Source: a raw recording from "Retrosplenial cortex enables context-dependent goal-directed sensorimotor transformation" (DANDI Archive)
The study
Thirsty head-fixed mice learn to lick for water after a brief whisker deflection, rewarded in only one of two alternating background noises; licking after a tone is always rewarded. The authors ask how context changes cortical activity from sensation to movement.

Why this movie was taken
One of many sessions; this one is a calcium-insensitive control. Awake mouse PB191 (female, P76) carries GFP (line inferred), so brightness changes reflect blood, movement or stray light, not calcium. One grey panel shows dF/F of the left dorsal cortex through the skull, minus each pixel's 25th percentile in the clip, -2.1% (black) to +4.1% (white). Anterior right, lateral up, midline along the bottom; the top right corner is outside the brain and can flicker. Approximate positions (x from left, y from top, %): whisker S1 (36,42), tongue/jaw M1 (74,52), whisker M1/M2 (70,81), retrosplenial (43,90). 200 frames, 0-29.85 s, 0.15 s apart, each averaging 15 raw frames; smoothed, enlarged 2x; no haemodynamic, motion or bleaching correction. Pixels 27.8 µm; single cells unresolved. Pink noise (whisker rewarded): whisker 2.9 s, lick ~3.4 s, water; no stimulus 10.1 s, lick ~10.5 s, no water; tone 18.9 s, lick ~19.4 s, water; no stimulus 29.3 s, no lick response. Other movements are unlisted.

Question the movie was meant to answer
Without a calcium indicator, does brightness change around stimuli, licks or at other times, and where?

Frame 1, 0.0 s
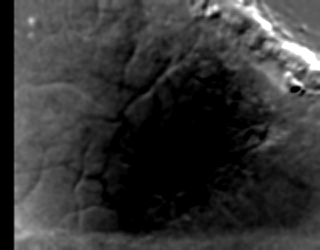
The dorsal cortex of an awake mouse is seen here through the skull: cortical cells carrying GFP, fed by pial arteries and drained by veins toward the midline. GFP does not report calcium, so neuronal firing cannot brighten it directly. Haemoglobin, however, absorbs both the excitation and the emitted light. In awake mice, active or moving cortex dilates its arterioles within about a second, and the added blood dims fluorescence until flow settles. The session will test how much signal a whisker deflection, a tone or licking produces by this route, or through brain movement, without any calcium indicator.

The cortex is not at a uniform baseline even before the first listed stimulus. A broad territory between whisker S1 and tongue/jaw M1, reaching almost to the midline, sits at or below -2.1%, while posterior cortex stays near its reference level. Dark branching vessels run along its posterior border, which fits a regional rise in blood volume. The territory probably includes limb sensorimotor cortex, so an unlisted limb or body movement just before the clip is a plausible cause. Paired bright and dark edges along vessels and at the brain's margin suggest that tissue displacement also contributes, and one frame cannot separate the two.

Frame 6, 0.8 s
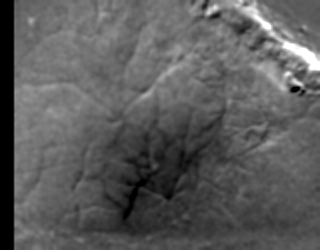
The cortex is clearing the extra absorption it started with, more than two seconds before the whisker stimulus. Recovery begins at the anterior and lateral edges, stalls around 0.3-0.5 s, then speeds up. By 0.8 s most of the territory is back near the surrounding level, leaving a medial patch beside posterior sensorimotor cortex. There the tissue recovers before the vessels: a branching trunk reaching the midline stays darkest, so it still carries extra blood. It could be a vein draining toward the sinus or an artery entering from the midline that remains dilated, and its lingering alone cannot decide between them.

A regain of at least about 2% in under a second is fast for ordinary relaxation of dilated arterioles. A movement ending, with a shift in brain position or venous pressure, may therefore contribute. The dark flank of the oblique vessel near whisker S1 fades, which fits either less blood or tissue sliding back. The brain margin's paired edges barely change, so they are poor evidence that displacement drove the large dimming.

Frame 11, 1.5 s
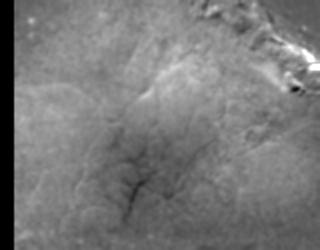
The cortex keeps clearing its medial patch, then the brain appears to settle back, still well before the whisker stimulus. From 0.8 to 1.5 s the patch lightens and its dark vessels thin out, a pace that fits blood leaving dilated vessels.

From 1.2 to 1.5 s fluorescence rises by about 0.3% per 0.15 s across lateral, sensorimotor and medial cortex alike. Only in the last step do fine vessel edges fade across the field, while the bright band at the brain's margin narrows by about half. The two changes therefore differ in timing: the broad brightening began before the edges faded, so displacement explains the edges better than it explains the whole rise. The brain has probably moved closer to its usual position under the skull, perhaps as the mouse made or ended an unlisted movement, on top of a loss of blood or pressure that had already begun.

The medial branching trunk stays dark through this step without a matching bright flank, so it more likely still holds extra blood than marks displaced tissue.

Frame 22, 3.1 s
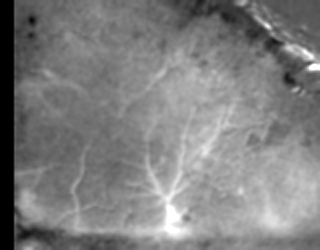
Just after the whisker deflection at 2.9 s, the cortical surface loses venous absorption within about 0.3 s. A tree of vessels converging on the midline, probably bridging veins draining to the sagittal sinus, turns bright along its length, brightest where its trunk meets the midline. Few of these vessels have dark flanks, so narrowing or emptying fits better than sideways shift. The brain's margin darkens and lateral spots invert, so tissue moves too. Probably a body movement or bracing evoked by the stimulus presses the brain toward the skull and squeezes superficial veins, before the lick at ~3.4 s. In other awake mice, veins draining to this sinus also lose haemoglobin at locomotion onset, before cortical blood volume rises (PMC11931294). Functional hyperaemia would be slower and would dim fluorescence. Whisker S1 does not stand out, while anteromedial cortex near whisker M1/M2 brightens, mimicking motor activation.

Before this, the medial patch refilled, darkest at 1.8-2.4 s, then cleared, so the brightening at 1.5 s was transient. The earlier dark trunk lies posterior to the bright tree and does not brighten with it, so it is a different vessel and may be an artery.

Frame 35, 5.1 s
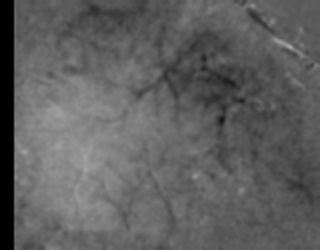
The cortex stays displaced, its superficial vessels poor in blood, through the rewarded lick, then brightens broadly before its blood returns. The midline vessel tree remains bright until 4.5 s, fades by 4.8 s and is gone by 5.1 s, and the brain margin's distortion collapses alongside it. This fits sustained bracing, licking or drinking, although later licks are not listed. The whisker M1/M2 brightening disappears too, supporting a mechanical rather than local origin.

Posterolateral cortex is already below -2.1% at 3.3 s, by the time of the lick; the loss spreads to its maximum near 3.8 s and recovers by 4.2 s. So deep and brief a loss, not confined to vessels, is probably shadowing or tilt at the edge rather than hyperaemia.

From 3.8 to 4.5 s most of the cortex brightens again, whisker S1 by more than 2%, peaking about 1.1 s after the lick. Lower blood volume is plausible, but the easing posture may contribute. Fluorescence then falls everywhere from about 4.7 s, and by 5.1 s dark branching vessels mark a focus between whisker S1 and tongue/jaw M1, probably including orofacial sensory cortex. Arteriolar dilation is plausible 1.3 s after the lick, but its onset as posture resets also suggests passive refilling.

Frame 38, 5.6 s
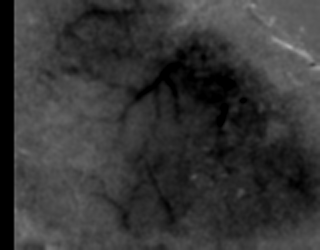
Blood keeps filling sensorimotor cortex, and arterial dilation becomes the better explanation for a dimming already under way by 5.1 s. The loss continues at about 0.3-0.7% per 0.15 s, no faster than before, and by 5.6 s patches and vessels between whisker S1 and tongue/jaw M1 pass below -2.1%. A vessel that divides from a lateral trunk into finer medial branches darkens and looks broader, without an obvious bright flank. That layout suggests a middle cerebral artery branch, though the recording cannot confirm it.

Tissue around it darkens almost together, and the loss extends to anterior motor cortex and the vessels near the midline. Whisker S1 lies at the posterior edge of the darkest area but has itself lost nearly 3% from its peak, so the change is widespread rather than confined to one area.

The brain margin shifts little now, so displacement explains little of this part. Because dimming began while the posture was easing, passive refilling may have started it, but the continuing loss after the margin settles favours hyperaemia from licking and drinking. The steep pace leaves room for a venous pressure rise during another unlisted movement.

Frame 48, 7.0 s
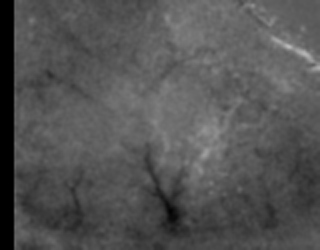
The cortex reaches its fullest blood load at about 5.8-6.0 s, roughly 2.5 s after the lick, then clears, with its vessels emptying in sequence. The lateral branching vessel and surrounding tissue recover first, mostly between 6.3 and 6.6 s, and the vessel is barely visible by 7.0 s. An oblique vessel at the midline behind the main trunk fades with it, so both are probably arterial.

The medial trunk is only a thin line at 5.6 s. It darkens and broadens by 5.8-6.0 s and remains darkest at 7.0 s, as do finer vessels meeting the midline posteriorly. This is the same tree that emptied at 3.1 s, so late filling and slow clearing fit veins receiving blood after dilated arteries relax. The trunk that lingered at 0.8 s follows the oblique vessel's course instead, so it was probably an artery rather than this vein.

Whisker S1 loses about 3% from its peak, compared with about 4% in tongue/jaw S1, and auditory cortex falls as far as whisker S1. The response is therefore brain-wide rather than specific to whisker touch, which fits movement or arousal better. The brain margin stays steady, but such abrupt filling and clearing still allow a pressure contribution.

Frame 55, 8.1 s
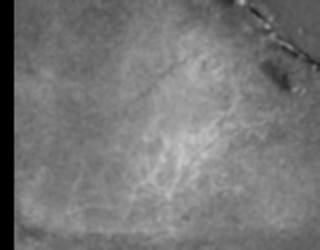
The cortex holds its residual venous load until 7.8 s, then loses it within about 0.3 s as the brain shifts again. Until then, the medial trunk and the finer posterior vessels darken and lighten only slightly between frames, so the slow drainage expected after dilation has nearly stalled. Meanwhile the kinked vessel running through the medial patch to the midline turns faintly bright, so it has moved opposite to the trunk and is probably an artery relaxing past its earlier calibre.

By 8.0 s the trunk thins and sensorimotor cortex brightens, while the brain's margin is only starting to distort. By 8.1 s the margin inverts and fine bright vessels converge near the trunk's former site. Arterioles cannot relax this fast, so an unlisted movement probably squeezed superficial veins, as at 3.1 s. No listed stimulus or lick falls here, so this state needs neither. The trunk's rapid loss also fits a compressible vein.

The sharp dark patch beside the anterolateral margin appears only with the inversion, so displacement or shadowing explains it better than hyperaemia. The broad brightening reaching M1/M2 and retrosplenial cortex could otherwise pass for activation.

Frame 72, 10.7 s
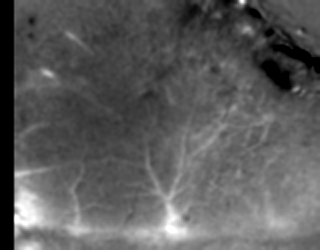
The cortex is thrown back into its squeezed, displaced state around the unrewarded lick at ~10.5 s, more strongly than at 8.1 s. In between it partly resets: the broad brightening subsides by 8.6 s, and the midline trunk dips dark at 8.6-9.0 s, then turns faintly bright at 9.3 s. It turns strongly bright in a single step at about 10.4 s and stays so to 10.7 s. One vessel reversing along the same course fits a compressible vein losing and regaining blood, although sideways shift adds to it.

At 10.4 s the squeeze is already near full strength, just before the listed lick and 0.3 s after the no-stimulus trial began. It therefore looks like bracing or lick preparation rather than a consequence of licking. The vessel tree stands out with a second vessel behind it and a saturated patch at the posteromedial edge, perhaps near a venous sinus. The margin and the anterolateral patch blacken over the next frames, later than the veins, again pointing to displacement or shadow. Neither whisker deflection nor water is needed, since neither occurred; whisker S1 is mildly dark, while retrosplenial and M1/M2 brightening could mimic activation.

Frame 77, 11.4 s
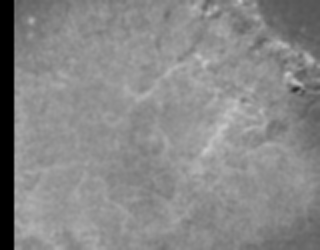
The cortex leaves its squeezed, displaced state within about 0.3 s of 10.7 s, then brightens almost everywhere by a different route. The midline vessel tree and the posteromedial patch fade together by 10.9 s, and the black areas at the margin largely clear by 11.1 s, so veins probably refill as the brain settles back. Fine dark vessel segments, some with bright flanks, appear briefly at 10.8-11.1 s, mixing refilling with small sideways shifts.

From 11.1 to 11.4 s, fluorescence rises by roughly 1% or more across the cortex, including whisker S1, without renewed inversion of the margin. The suspected middle cerebral artery branch turns from dark to bright along part of its course, and an oblique anterior vessel brightens too. Lower blood volume is plausible, perhaps with arterial narrowing, but the speed leaves room for pressure or movement. The area outside the brain does not brighten, arguing against uniform stray light. No hyperaemic dimming has followed this unrewarded lick yet, but only 0.9 s has passed.

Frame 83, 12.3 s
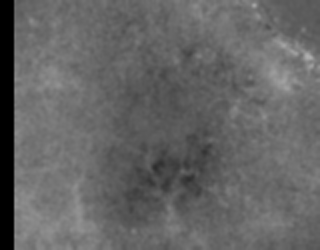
Sensorimotor cortex now takes on blood after the unrewarded lick, and the broad brightening reverses nearly everywhere at once. The brightening peaks near 11.7 s, when a medial patch, probably limb sensorimotor cortex, is already less bright than its surroundings. From about 11.9 s, some 1.4 s after the lick, whisker S1, tongue/jaw cortex and the medial patch all fall together, by roughly 1.5-1.8% up to 12.3 s. The medial patch looks darkest because it started lower, not because it leads. Mottled dark spots within it probably mark small pial vessels filling.

The suspected middle cerebral artery branch and the anterior vessel lose their bright segments as the loss develops, and the margin's distortion eases rather than grows. Arteriolar dilation with rising blood volume therefore fits better than a new displacement, although so fast and so uniform a loss still suggests a pressure contribution. A short bright vessel beside the midline remains, so venous filling has not clearly begun there.

Neither water nor whisker touch is required. The near-simultaneous fall points to an arousal- or movement-linked drive to the whole dorsal cortex rather than to one body representation.

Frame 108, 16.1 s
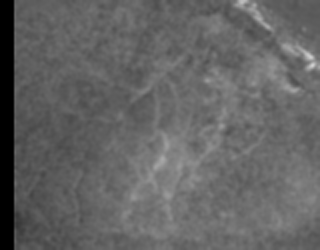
Sensorimotor cortex completes its blood filling and clears it, then its arteries probably narrow beyond their starting calibre. Among these frames, dimming is deepest at 12.9 s, about 2.4 s after the unrewarded lick, close to the delay after the rewarded one. Whisker S1 takes part fully, losing about 2.7% from its peak without whisker touch, so blood there follows movement or arousal rather than touch alone.

By 13.5 s anterior and lateral cortex has recovered, while the medial patch lags. No dark midline trunk lingers, so late venous filling is not evident this time. By 14.1 s fine vessels are bright where that patch had been, before the brain's margin distorts at about 14.7 s. Displacement alone therefore explains them poorly; arterial constriction after dilation is plausible.

By 16.1 s the bright tree includes a lateral trunk dividing medially, resembling the suspected middle cerebral artery branch. That trunk had a dark and bright edge pair at 15.5 s, however, so tissue shift from an unlisted movement now contributes too.

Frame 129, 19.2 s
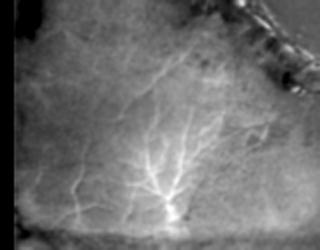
Sensorimotor cortex stays short of blood for about two seconds, then its surface veins are squeezed around the tone. From 16.5 to 17.7 s the medial patch that had filled after the unrewarded lick brightens as tissue, not just along vessels, while the brain margin's offset hardly changes. This favours sustained arterial constriction over the tissue shift raised at 16.1 s. By 18.6 s the patch fades only partly, while posterior cortex darkens slightly, perhaps as blood slowly returns there.

At 18.9 s, as the tone sounds, nothing has changed. The whole cortex brightens by about 0.5% in the next 0.15 s, whisker S1 included, and by 19.2 s, before the listed lick, the vein tree converging on the midline is strongly bright, the margin inverts and the posterolateral corner goes black. The kinked vessel of the quiet phase remains as a fainter segment between its limbs, so the two are distinct, probably artery and veins. The onset after the tone and the match with 3.1 s suggest bracing or lick preparation after either stimulus. Retrosplenial and M1/M2 brightening again needs no sensory response.

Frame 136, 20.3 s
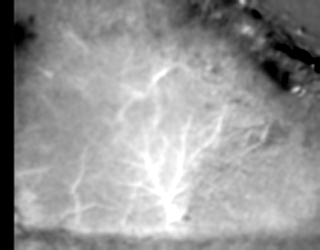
The cortex stays squeezed through the tone-evoked lick at ~19.4 s, and a wider loss of absorption then adds to it. The midline vein tree remains bright, while the black posterolateral patch grows to its maximum near 19.8 s and has nearly cleared by 20.3 s. That matches its timing after the whisker-rewarded lick, which suggests a stereotyped lick or drinking posture after either stimulus. A small bright vessel swallowed by the patch reappears at 20.0 s, so shadowing or tilt still explains it better than blood.

From 19.8 to 20.3 s the tissue brightens broadly, including whisker S1 by nearly 2% without touch, as it also did about a second after both earlier licks. The straight oblique vessel lateral to the vein tree fades, while a stepped vessel lying along it, with medial branches like the suspected middle cerebral artery, brightens. Arterial constriction is plausible, perhaps arousal-driven; the veins brighten further too, so pressure or displacement must contribute. The anterolateral margin eases only partly. Hyperaemic dimming has not appeared 0.9 s after the lick, consistent with its longer delay earlier.

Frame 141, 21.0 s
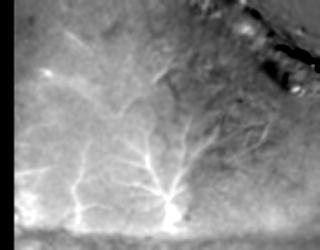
Sensorimotor cortex now begins filling with blood after the tone-evoked lick, while its surface veins stay squeezed. Tongue/jaw cortex eases from its peak at 20.4 s, falls clearly from 20.7 s, about 1.3 s after the lick, and steepens through 21.0 s. Whisker S1 does not turn until about 20.8 s. A dark vessel emerges medial to the stepped lateral one by 20.9 s and sharpens, probably an arterial branch dilating.

The midline vein trunk remains bright and the anterolateral margin hardly moves, so release from the displaced posture does not explain this dimming. That weakens the passive refilling suggested at 5.1 s and favours arteriolar dilation, though tissue shift may sharpen vessel edges. The anterior, fairly lateral lead resembles the whisker-rewarded trial, whereas the whole cortex fell almost together after the unrewarded lick. Orofacial activity during drinking would fit, but three licks cannot establish it.

Whisker S1 stays near the bright side of the boundary. Posteromedial cortex and its vessels brighten further, so blood volume changes are regional.

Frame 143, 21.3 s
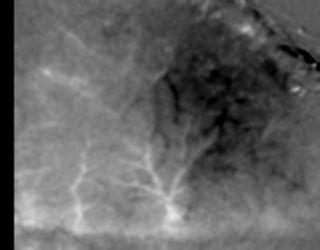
Sensorimotor cortex fills with blood faster, reaching its steepest loss about 1.7 s after the tone-evoked lick, with arterial inflow still the leading explanation. Tongue/jaw cortex loses about 1.1% in the single step from 21.0 to 21.1 s and a further 0.6% by 21.3 s, when a branching vessel next to tongue/jaw M1 and the vessel medial to the stepped lateral one approach or pass -2.1%. Surrounding tissue darkens with them, so small vessels and capillaries probably fill too. The dark branches lie just beyond the end of a midline vein limb that is still bright, which suggests arteries are dilating before the draining veins refill.

Fluorescence also falls across posterior cortex, whisker S1 by more than 1% over the same interval, and the stepped vessel, midline veins and posteromedial patch all lose brightness. The black areas at the anterolateral margin hold until 21.1 s and shrink only by 21.3 s, as the mouse's posture probably eases. The steepest loss therefore precedes this release, so passive refilling can at most prolong it. Dimming over tongue/jaw M1 could pass for reduced motor activity, although GFP does not report activity.

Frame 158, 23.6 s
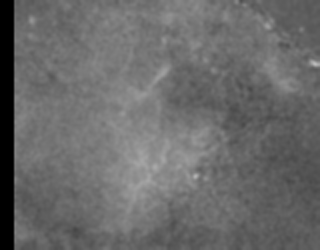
Sensorimotor cortex reaches its fullest blood load between about 21.6 and 22.1 s, 2.2-2.7 s after the tone-evoked lick, then clears it by 23.6 s. By 21.6 s the midline veins have mostly lost their brightness and the margin has settled, yet the dimming persists and spreads toward anteromedial frontal cortex. Arteriolar dilation therefore explains it better than posture, and the delay matches both earlier licks.

The branching vessel is darkest at 21.6 s and fades by 22.5 s, while diffuse tissue dimming lasts to about 22.8 s, so larger surface vessels empty before the small vessels beneath. At 21.6 s darkness also runs along or beside the formerly bright vein limb, so the branching vessel may not be purely arterial as suggested at 21.3 s.

No dark midline trunk follows, again leaving late venous filling unsupported. By 23.6 s an oblique lateral vessel, probably the suspected artery, and medial tissue brighten with the margin steady, suggesting mild constriction after dilation. Whisker S1 bottoms out near its reference level at 21.9 s, having lost about 2.7% since 20.6 s. That is nearly the loss seen after the whisker trial, here without touch, so most of its blood response is not tactile.

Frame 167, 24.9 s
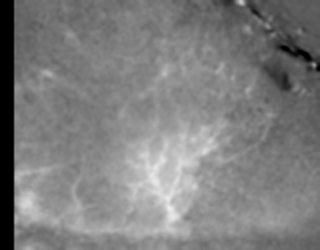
Sensorimotor cortex continues to lose blood after its hyperaemia, then an abrupt movement squeezes the surface veins again. From 23.6 to 24.6 s, about 4-5 s after the tone-evoked lick, the medial patch and the kinked vessel through it brighten gradually, and the oblique lateral artery joins them, while the brain's margin stays steady. This repeats the delayed brightening after the unrewarded lick, so arterial constriction following dilation fits better than displacement, and water is not required.

By 24.9 s, within 0.3 s, vein limbs converge brightly on the midline, a posteromedial patch lights up and the margin goes black. The bright band near tongue/jaw M1 turns dark as the margin inverts, so the tissue has probably shifted. The lateral artery fades rather than brightening with the veins, so the two processes separate by vessel as well as by speed. No listed stimulus or lick occurs here; an unlisted movement probably drives it. The accompanying retrosplenial and M1/M2 brightening therefore needs no task event.

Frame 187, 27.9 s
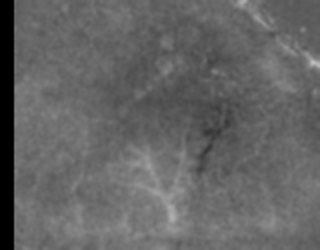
Sensorimotor cortex stays short of blood for about 2.5 s, then begins filling again with no listed stimulus or lick nearby. The movement at 24.9 s is brief: by 25.4 s the midline vein tree has largely lost its form and the black margin has mostly cleared. The medial patch nevertheless stays diffusely bright until 27.4 s, and the oblique lateral artery is clear around 25.5-26.4 s, so sustained arterial constriction outlasts the squeeze.

At 27.0-27.2 s vein limbs converge on the midline again in a second, weaker squeeze, partly gone at 27.3 s. From 27.6 s fluorescence falls across the cortex. By 27.9 s the patch is gone, the lateral artery has faded into fragments, and sensorimotor tissue dims around the same branching vessel seen at 21.0-21.6 s. That vessel darkens beside a vein limb that is still bright, which favours arterial dilation before venous refilling and weakens the doubt raised at 23.6 s. The margin shift by 26.9 s and the squeeze just after it suggest an unlisted movement as the trigger, with dimming following within about 0.6 s, sooner than after the licks. Spontaneous vasomotion remains possible.

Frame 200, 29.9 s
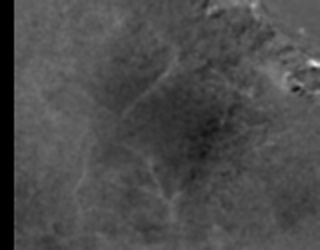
Sensorimotor cortex goes through another squeeze-then-fill cycle without a listed stimulus or lick response, and the recording ends with blood still accumulating. At 28.2 s the midline vein tree empties strongly and the margin inverts, then both partly reset by 28.5 s, so an unlisted movement is probable. The dimming under way at 27.9 s bottoms out near 28.4 s and lifts by 28.8 s. Tissue then brightens broadly, with the veins, by 29.3 s; this rise began before the no-stimulus trial and so needs no trial cue.

Dimming starts at 29.4 s, about 1.2 s after the squeeze, and deepens through 29.9 s with the anterolateral margin distortion changing little. Whisker S1 has by then lost about 1.6%, as much as its neighbours. The delay resembles those after licks, supporting movement- or arousal-linked dilation.

An oblique lateral vessel stays bright amid this final dimming. It keeps a straight course, like the displaced edge at 0.8-1.4 s, rather than the stepped course of the suspected artery, so it may be a neighbouring vein or a shift artefact. It does not overturn the arterial identity, which stays provisional. Even without a calcium indicator, blood and movement mimic cortical responses here.

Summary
Blood in this cortex absorbs GFP's excitation and emission light, so vessel filling dims fluorescence and emptying brightens it. Brain displacement adds further changes. Around each listed lick three phases follow in order. First, a midline-converging vessel tree, probably venous, brightens within about 0.3 s as the brain's margin distorts, before or at the lick (3.1, 10.4, 19.2 s); it also does so without listed events (8.1, 24.9, 28.2 s, weaker near 27.1 s). Bracing or movement probably squeezes surface veins and shifts tissue. Second, nearly all cortex brightens by about 2%, peaking 0.9-1.2 s after the lick (4.5, 11.7, 20.3-20.6 s), from lower blood volume, pressure or posture. Third, the cortex dims from about 1.0-1.4 s and is darkest 2.2-2.7 s after the lick (5.8-6.0, 12.9, 21.6-22.1 s), which fits arteriolar dilation with pressure contributing. Medial vessels and tissue then brighten, possibly through constriction (from about 7.5 s, 14-18 and 23.6-27.4 s). The midline tree fills late at 6-8 s, as veins should, while a kinked medial vessel, dark at 0.8 s, clears early and later brightens, as an artery should; identities remain provisional.

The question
Yes: brightness changes by several percent without a calcium indicator, around stimuli, licks and unlisted moments. The fast phase involves midline vessels, the margin and broad retrosplenial and M1/M2 brightening. The slow dimming spans the dorsal cortex, deepest between whisker S1 and tongue/jaw M1 or medially, and also appears at 0.0 and 29.9 s without a listed lick nearby. Whisker S1 shows no distinct early whisker response: it rises about 0.5% just after the whisker and just after the tone, as its neighbours do. It then loses about 2.7-3.2% after all three licks, with or without touch. In other mice, GFP fluorescence also changes at locomotion onset by about 1%, attributed mainly to blood (PMC12119086).

The movie clearly answers whether and where, but only partly what causes it. It has one trial of each type and unlisted movements, so the split between blood and displacement remains unresolved.

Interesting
1. Deep dimming recurs every 6-9 s (0.0, about 5.9, 12.9, 21.9 and 29.9 s), close to spontaneous vasomotion (studied at 0.05-0.25 Hz in awake mice, PMC12361817). Licks nevertheless fix its timing: over eleven licks in four GFP recordings from three mice, including this one, a trough follows after 1.4-2.9 s, far more consistently than at random times. Whether each lick evokes a dilation or resets an ongoing rhythm is open. Long recordings without tasks, with body video and pupil tracking, would test it.

2. Midline veins stay bright while neighbouring tissue dims, and after the tone the steepest dimming (21.0-21.1 s) comes before the margin resets. Veins may remain compressed while arterioles and capillaries fill. In other awake mice, draining veins lose haemoglobin at locomotion onset before cortical blood volume rises (PMC11931294). Two-photon vessel diameters and flow direction, with green-light reflectance, would distinguish filling from displacement.

3. Anterior lateral cortex dims 0.15-0.3 s before posterior cortex after the rewarded licks, whereas after the unrewarded lick the whole cortex falls almost together and less deeply. Drinking may recruit orofacial territory on top of a brain-wide response. Confidence is low from three licks and one- or two-frame differences. Averaging many rewarded and unrewarded licks, with jaw and limb tracking, would test this.

